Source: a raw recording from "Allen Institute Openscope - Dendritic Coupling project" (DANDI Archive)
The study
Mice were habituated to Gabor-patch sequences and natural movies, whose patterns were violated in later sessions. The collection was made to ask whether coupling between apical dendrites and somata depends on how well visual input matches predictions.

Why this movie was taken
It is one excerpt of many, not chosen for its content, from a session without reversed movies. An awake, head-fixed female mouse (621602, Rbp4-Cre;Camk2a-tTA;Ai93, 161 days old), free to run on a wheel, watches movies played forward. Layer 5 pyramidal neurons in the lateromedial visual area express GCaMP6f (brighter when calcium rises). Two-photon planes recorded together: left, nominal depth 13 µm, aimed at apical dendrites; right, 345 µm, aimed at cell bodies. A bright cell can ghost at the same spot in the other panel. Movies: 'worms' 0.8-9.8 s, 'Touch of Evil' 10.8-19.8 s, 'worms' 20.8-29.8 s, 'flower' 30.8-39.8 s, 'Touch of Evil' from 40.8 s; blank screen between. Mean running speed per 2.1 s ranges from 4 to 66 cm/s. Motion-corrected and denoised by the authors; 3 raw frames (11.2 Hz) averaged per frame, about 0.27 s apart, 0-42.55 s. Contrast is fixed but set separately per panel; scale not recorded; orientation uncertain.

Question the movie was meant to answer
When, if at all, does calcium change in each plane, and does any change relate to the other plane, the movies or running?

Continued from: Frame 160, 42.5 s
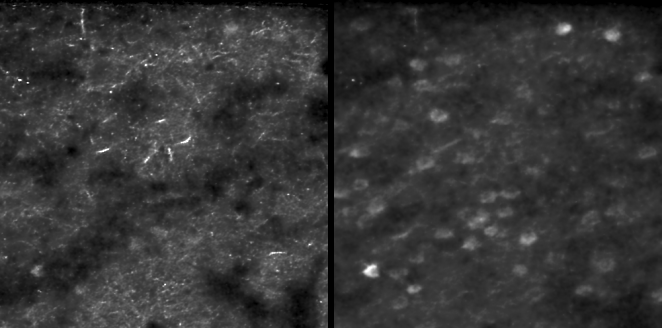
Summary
Layer 5 pyramidal neurons receive input at somata and basal dendrites and, near the pia, at apical tufts. GCaMP6f shows calcium from spiking at the soma and, in tufts, from back-propagating spikes or local dendritic events, which it cannot separate. Somata mostly fired in turn, in bursts that decayed over about a second or stayed high through probable continued firing, as in a left-edge soma (16.1-18.7 s). At most moments only a few tuft segments were lit. Wider scatter came at 6.2-6.7 s, at 11.5-12.0 s and 41.5-42.0 s just after 'Touch of Evil' began, at 23.5 s during 'worms', and at 31.6-32.1 s after 'flower' began; somata rose alongside. Strong somatic bursts at 14.5, 18.2 and 33.7 s brought no new widespread tuft event. Firing also continued through blank screens (20.6, 30.5 s). Left-edge puncta stayed lit longest (8.3-11.8, 19.0-21.7, 34.0-35.9 and 37.5-39.1 s). One edge soma remained bright throughout, probably from high baseline indicator.

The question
Partly answered. Both planes change clearly and often. Relation to the movies: the two 'Touch of Evil' onsets, 30 s apart, recruited nearly the same tuft segments (17 of 23; pattern correlation 0.80 between 11.8 and 41.7 s) and several of the same somata, whereas the 'flower' onset recruited others (correlation near 0). Repeats of 'worms' also matched in part at equal movie times, more in somata than tufts. This strongly supports stimulus-locked responses, limited by two showings per movie. A right-edge soma fired within 0.4 s of three of four movie offsets. Relation between planes: activity in the two rises and falls together, and more tuft segments closely match a soma elsewhere in the field than when the planes are time-shifted (39% against at most 15%). Shared visual drive could produce this without one-cell coupling, no trunk is visible, and some events stay somatic (33.7 s) or tuft-dominated (22.2 s). Running: speed averaged over 2.1 s showed no clear correlation with activity in either plane. Cells burst at 4 cm/s (14.5 s), and the fastest running (66 cm/s, 36.2-38.3 s) was relatively quiet. Brief running effects remain untested, and speed was similar at both 'Touch of Evil' onsets.

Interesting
1. The recurring 'Touch of Evil' tuft set is best matched by a central-cluster soma that peaked with it both times and had no comparable event otherwise. The soma brightest at 11.5 s was weak at 41.5 s. Left-hand members also lit at 3.2-3.5 s without the rest, so the set spans more than one source. Some repeats are late: a lower-left soma and lower-right branch returned about 0.5 s later. In the same mouse three days later, stationary, two 'Touch of Evil' onsets did not share a pattern, though cells and image plane may differ. Confidence: high for recurrence, low for partnership. Test: many repeats while still and running, then trace trunks through a volume.

2. Two soma-tuft pairs recur. An upper-right soma and upper-left segments share events near 3.5, 17.4 and 23.5 s; a central soma and two lower-left segments share 31.8, 32.9 and 36.7 s. In primary visual cortex, layer 5 tufts and somata are highly coupled and under 3% of tuft events were restricted to one branch (PMC6974354), so scattered segments here may be slices of several neurons' tufts. Confidence: moderate for co-activity, low for identity. Test: sparse labelling with volumetric imaging.

3. Left-edge puncta repeatedly stay lit for seconds while neighbouring segments clear. This could be prolonged or repeated local calcium entry, slow clearance, or varicosities of a separate axon. Somata likewise range from brief flares to seconds-long elevation; Rbp4-Cre labels both intratelencephalic and pyramidal tract neurons in somatosensory cortex (PMC11469677), so class might matter. Confidence: high for persistence, low for cause. Test: faster imaging, reconstruction, retrograde labelling and local NMDA-receptor or calcium-channel block.

